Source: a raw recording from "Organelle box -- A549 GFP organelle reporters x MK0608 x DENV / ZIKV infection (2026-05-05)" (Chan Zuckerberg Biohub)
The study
Live human lung adenocarcinoma A549 cells carrying one GFP organelle marker and one mCherry virus reporter are imaged with or without dengue or Zika virus, in MK-0608 (an inhibitor of viral genome replication) or its solvent DMSO.

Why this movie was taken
It is one of 16 fields of an uninfected well given 30 µM MK-0608, a control for the drug without virus; uninfected DMSO fields (well B2) are the comparison. Top left: GFP-SEC61B, endoplasmic reticulum marker. Top right: label-free phase, one plane. Bottom left: mCherry pAL40, a DENV infection sensor; from general knowledge, such sensors are anchored in the endoplasmic reticulum and move to the nucleus when cut by viral protease. Bottom right: merge, GFP green, mCherry magenta. Spinning-disk confocal, 0.353 µm per pixel, four frames at 0, 6, 12 and 18 h after the first; drug timing is not given. GFP is a maximum projection that may miss part of the cells' depth; gamma is 0.7, contrast is fixed and bright parts can saturate. Bleaching, drift and focus are uncorrected; events between frames are unseen, and fields may overlap.

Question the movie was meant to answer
Without virus, do the endoplasmic reticulum marker, the sensor's location or the cells' appearance and number change over 18 h in MK-0608, and does this differ from DMSO?

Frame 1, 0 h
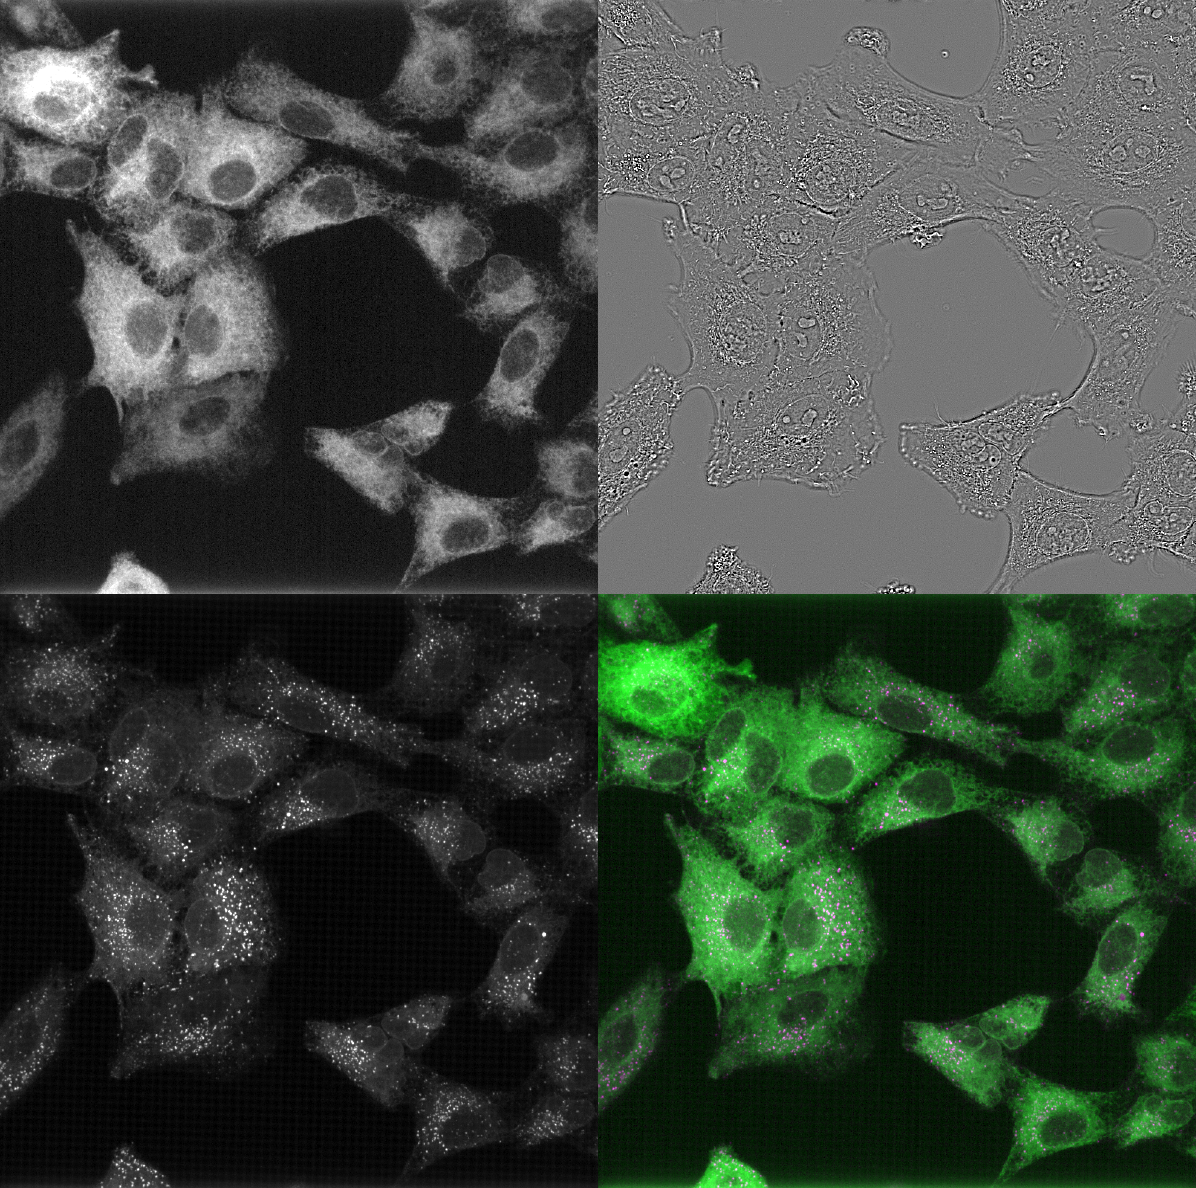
These A549 cells are lung epithelial cells without virus, so the experiment asks whether MK-0608 alone disturbs them. SEC61B is part of the translocon that passes new proteins into the endoplasmic reticulum (ER), and its GFP tag maps that membrane network and the continuous nuclear envelope. The sensor is probably held on the same membranes until dengue protease cuts it and frees mCherry to enter the nucleus, as in a published reporter of this design (PMC9640912). MK-0608 is a nucleoside analogue that, once phosphorylated, blocks viral RNA polymerase (PMC4862633). With no virus, any change would reflect the drug, culture growth or handling, and only the DMSO wells can separate these.

The cells now look healthy: about 28 of them lie flat in connected islands, with over a quarter of the substrate still open, and phase contrast shows clear nucleoli. Their ER is dense around the nucleus and thins to a lacy network at the edges, while GFP level varies widely from cell to cell, probably through unequal expression.

The sensor appears uncut: it gives a faint cytoplasmic and nuclear-rim signal, and most nuclear interiors carry only about three-quarters of the diffuse signal around them. The few nuclei that stand out lie beside thin cytoplasm and show no bright filling. The many bright cytoplasmic puncta are probably lysosomes or autophagic bodies, because mCherry resists acid and keeps fluorescing in lysosomes (PMC3931630), although sensor aggregates are possible. Because drug timing is unknown, this frame may not be a pre-drug baseline.

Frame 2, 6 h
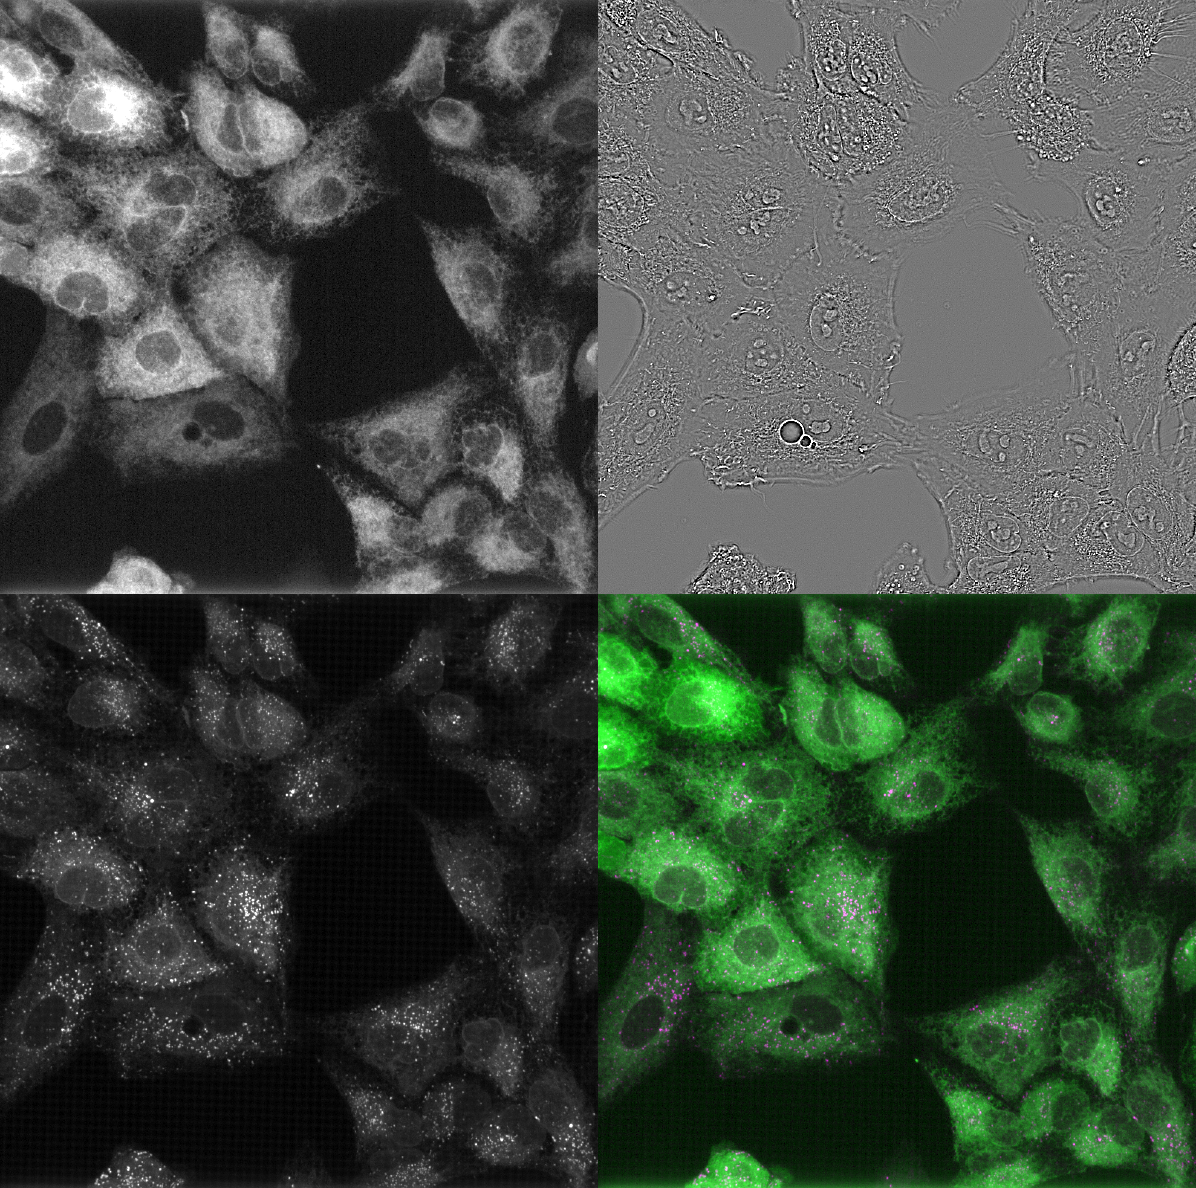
The A549 cells keep moving and spreading without general harm from the drug. Islands have rearranged, and open substrate has fallen from about 29% to 18% of the field. About 36 cells now occupy it against 28 before, including several with bright GFP where one stood out. Division probably contributes alongside migration. Two small cells lie side by side at the upper gap, and below them two cell bodies form a raised dome with their nuclei pressed together; either could be recent daughters. A compact cell cut off by the field edge, with smooth rather than lacy GFP and a sharp margin, may be rounding for mitosis, but no chromosome plate is in view. Another compact, granular cell beside the upper gap still has a nuclear rim and could be newly divided or stressed.

The SEC61B network remains dense around nuclei and lacy at the margins, with no general collapse or swelling. One dim cell now has a round body about 7 µm wide beside its nucleus, with smaller ones next to it. The large one excludes both markers. Its phase is lower than the cytoplasm's, the reverse of a thick rounded cell against its surroundings, so it is more likely a fluid-filled vacuole than a dense lipid droplet. Several cells have paired, notched or lobed nuclei, but paired nuclei were present earlier, so this is not clearly a drug effect.

The sensor still shows cytoplasmic puncta and no nuclear accumulation, as expected without viral protease.

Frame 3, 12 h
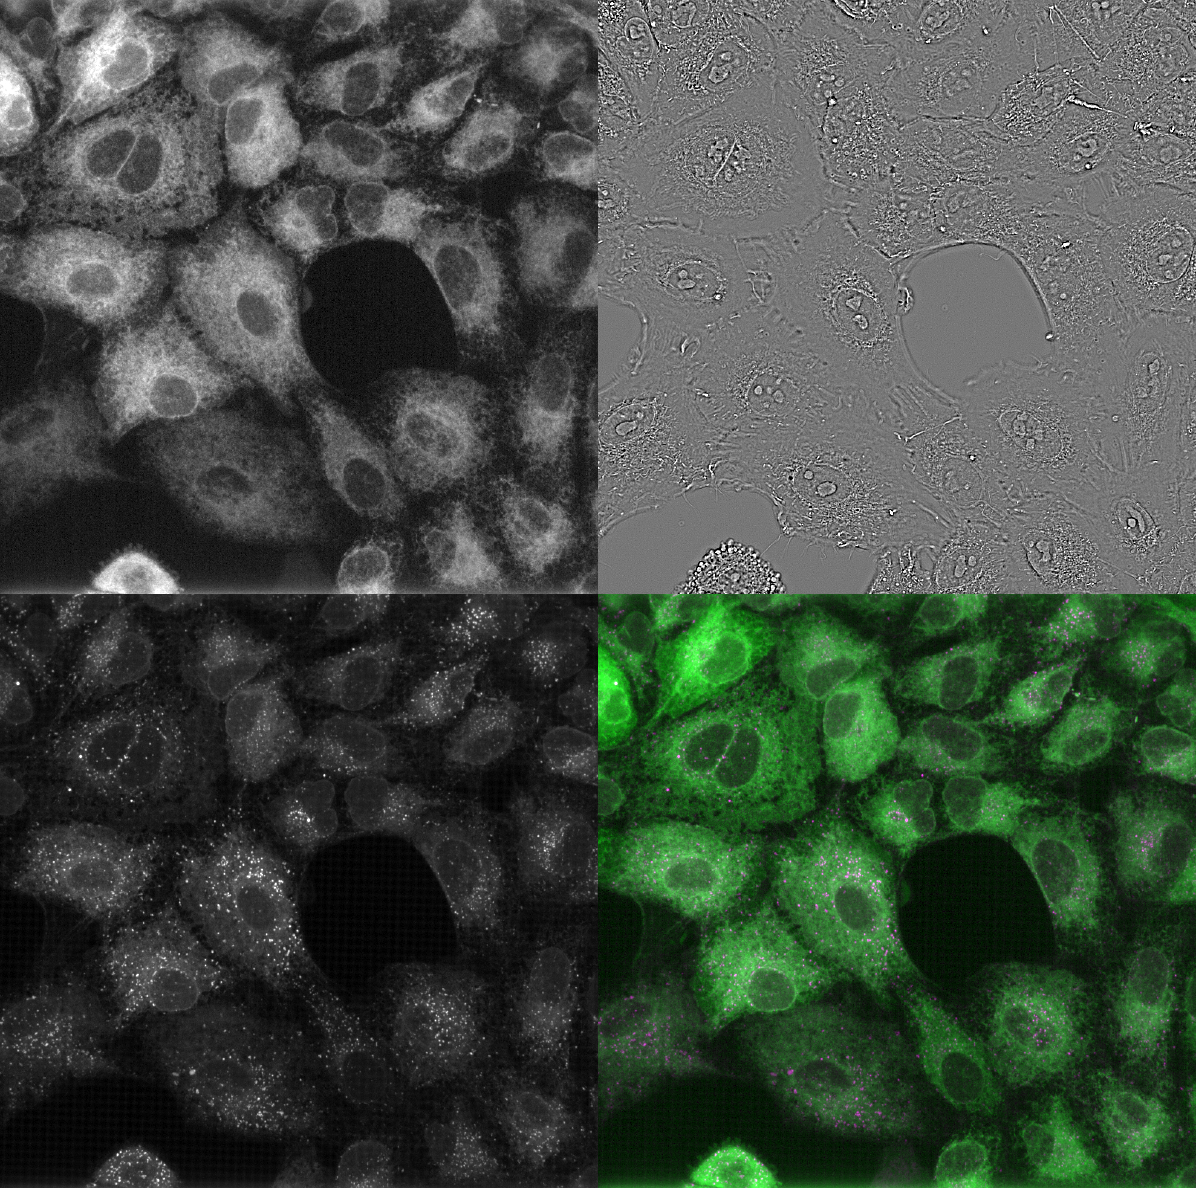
The A549 cells are closing the culture into a near-continuous sheet: open substrate has fallen from about 18% to 8% of the field, the upper gaps are covered, and the central gap has shrunk from about 2,800 to 1,560 µm², leaving a rounded hole. A second gap remains at the lower border. The smooth, curved margins along much of the hole suggest edge tension, perhaps from actomyosin, which is unlabelled here. Cell number hardly changes, at about 37 against 36, so this closure comes mainly from spreading and migration; the upper right gains cells while the other regions gain none or lose some.

SEC61B still marks a dense perinuclear ER and a fine peripheral network, so drug exposure has not visibly disrupted it. The large vacuole-like body is gone from what is probably the same dim cell, favouring a transient fluid vacuole over a stable lipid droplet. A broad cell at upper left has two closely apposed nuclei, with sensor puncta lined up along the groove; it probably was already binucleate at 6 h. The brightly labelled cell at the bottom edge, present since 0 h, has drawn up into a granular dome and may be stressed or rounding, but it is isolated.

The sensor remains in the cytoplasm and at nuclear rims, with no nuclear accumulation.

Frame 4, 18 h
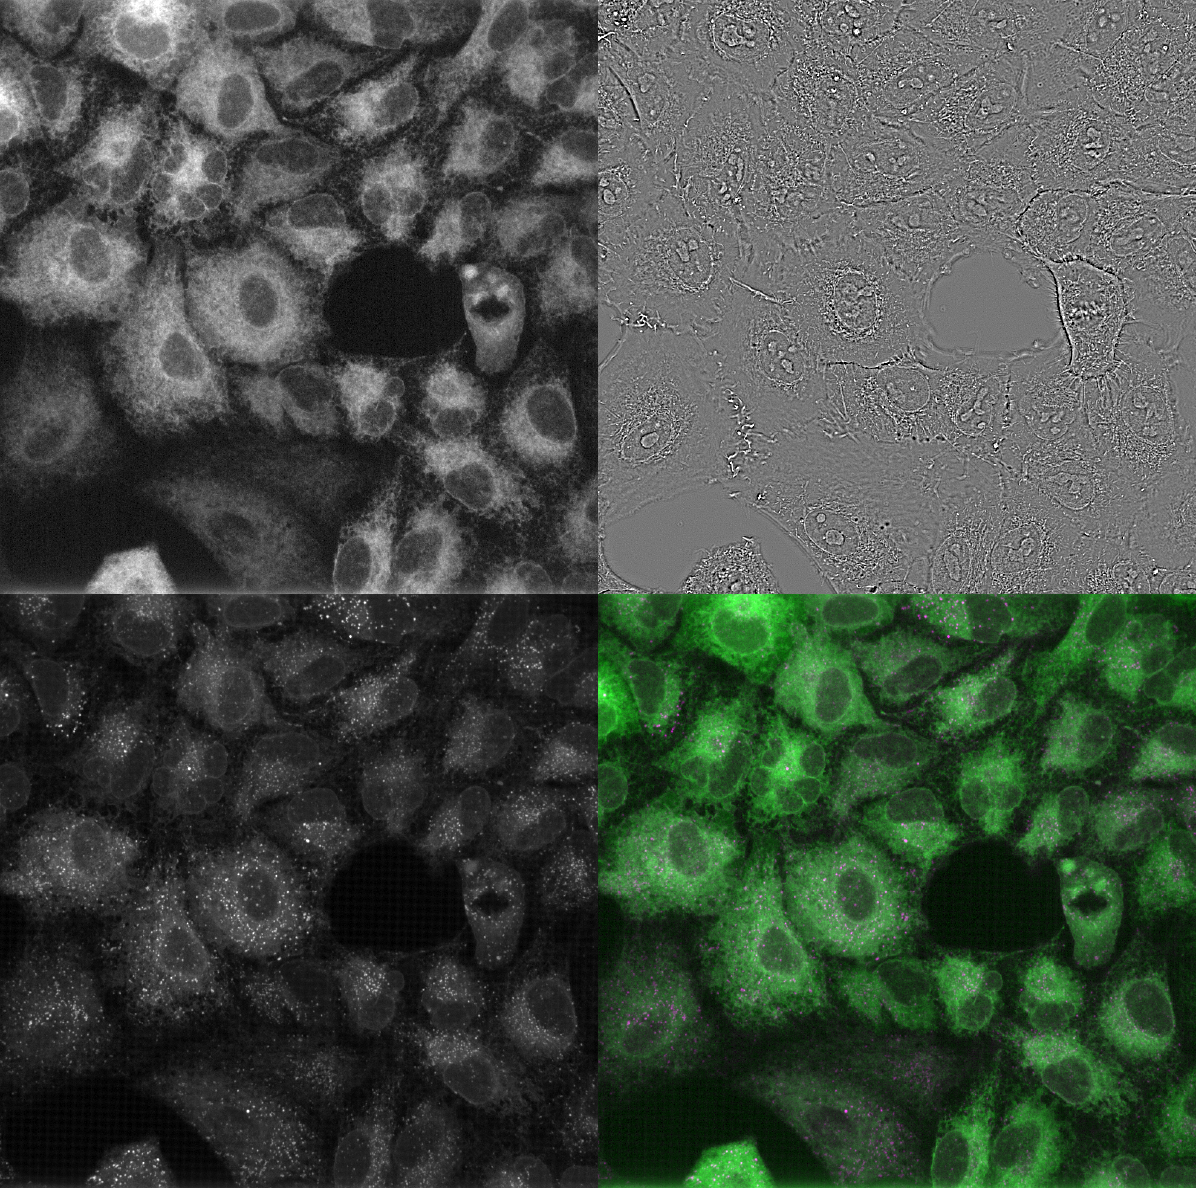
The A549 cells are still cycling: beside the hole, which has shrunk from about 1,560 to 920 µm², one has drawn in its margins and lost its nuclear rim. SEC61B and the sensor are both excluded from a central zone about 12 µm long around a dense band in phase, probably chromosomes at metaphase. The same cell's bright SEC61B bodies also carry sensor. Shared exclusion and shared bodies support ER anchoring of the sensor. Cell number is about 40 against 37, so division is probably adding cells to the sheet, alongside migration.

The large binucleate cell is gone; two smaller cells with multilobed or fragmented nuclei occupy its place. They are probably daughters of a faulty, perhaps multipolar division between frames, although neighbours could have moved in. Similar nuclei appear in several cells around the hole and seem commoner than at 12 h, though several were also visible at 6 h. Uninfected DMSO fields contain lobed and multiple nuclei too, so MK-0608 is not needed to explain them; whether it raises their frequency needs counts.

The granular bottom-edge cell persists and looks flatter, weakening the stress reading. Interphase ER remains lacy, and no nucleus fills with sensor over 18 h. Bright sensor puncta have thinned, from about 3.6% of cell area at 0 h to 2.3%. The DMSO fields show a similar direction, so spreading, turnover or bleaching fits better than a drug effect.

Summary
A549 cells move, spread and divide to form an epithelial sheet. SEC61B maps their ER and nuclear envelope, and the sensor probably stays on these membranes while no viral protease is present to cut it. At 0 h, about 28 flat cells lay in islands with over a quarter of the substrate open. By 6 h the islands had rearranged, about 36 cells were present, some possibly recent daughters, and one dim cell contained a large round body that excluded both markers. By 12 h the body was absent from what is probably the same cell, and open substrate was down to about 8%: a smooth-edged central hole and a gap at the lower border, with little change in cell number. By 18 h the hole was smaller, about 40 cells were present, and one cell beside the hole appeared to be in metaphase, so MK-0608 had not prevented every cell from entering mitosis. Several cells had lobed or multiple nuclei. Interphase ER remained dense around nuclei and lacy at the edges. The sensor stayed as cytoplasmic puncta, which became sparser, and faint nuclear rims.

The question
The movie answers the first part for this field. The SEC61B network shows no collapse or swelling in interphase cells, and no nucleus fills with sensor: the nuclear signal stays at about three-quarters of the diffuse signal around it in all four frames. Cells rise from about 28 to 40, through division, migration or both. They stay attached and look mostly healthy.

Three DMSO fields, viewed separately, show the same broad course: open substrate shrinks, the ER stays lacy and sensor puncta become sparser; the two checked for sensor location show no nuclear filling. GFP in the cells falls by about 13% here, against changes from a 12% fall to a 6% rise in the DMSO fields, so no drug-specific ER change stands out. Lobed and multiple nuclei occur in DMSO too. This is no proof of equivalence: there is one well per condition, fields may overlap, starting density differs, drug timing is unknown, expression varies and bleaching is uncorrected. Modest effects on division or nuclear shape remain open.

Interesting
Several cells have lobed or multiple nuclei, clearest around the hole at 18 h, but also at lower right at 6 h. Because DMSO fields show them as well, they may reflect faulty mitosis typical of this aneuploid line, and a drug contribution is uncertain. Blinded counts in more wells, with a chromatin marker and frequent imaging, would test it.

The 18 h mitotic cell stays elongated and has bright SEC61B bodies near one end that also carry sensor, so they are probably clustered ER membrane; blebs or a stressed division remain possible. A rounded, probably mitotic cell in another drug-treated field has a similar bright body. Metaphase is likely, but the bodies' nature is unclear. Imaging every few minutes with DNA and membrane dyes, in both treatments, would show their fate.

The round body at 6 h, about 7 µm wide, excludes SEC61B and the sensor and is absent by 12 h. Its phase is lower than the cytoplasm's, so a transient fluid vacuole is more likely than a lipid droplet, with moderate confidence, because cell identity is inferred. Dextran uptake and a neutral-lipid dye would separate them.

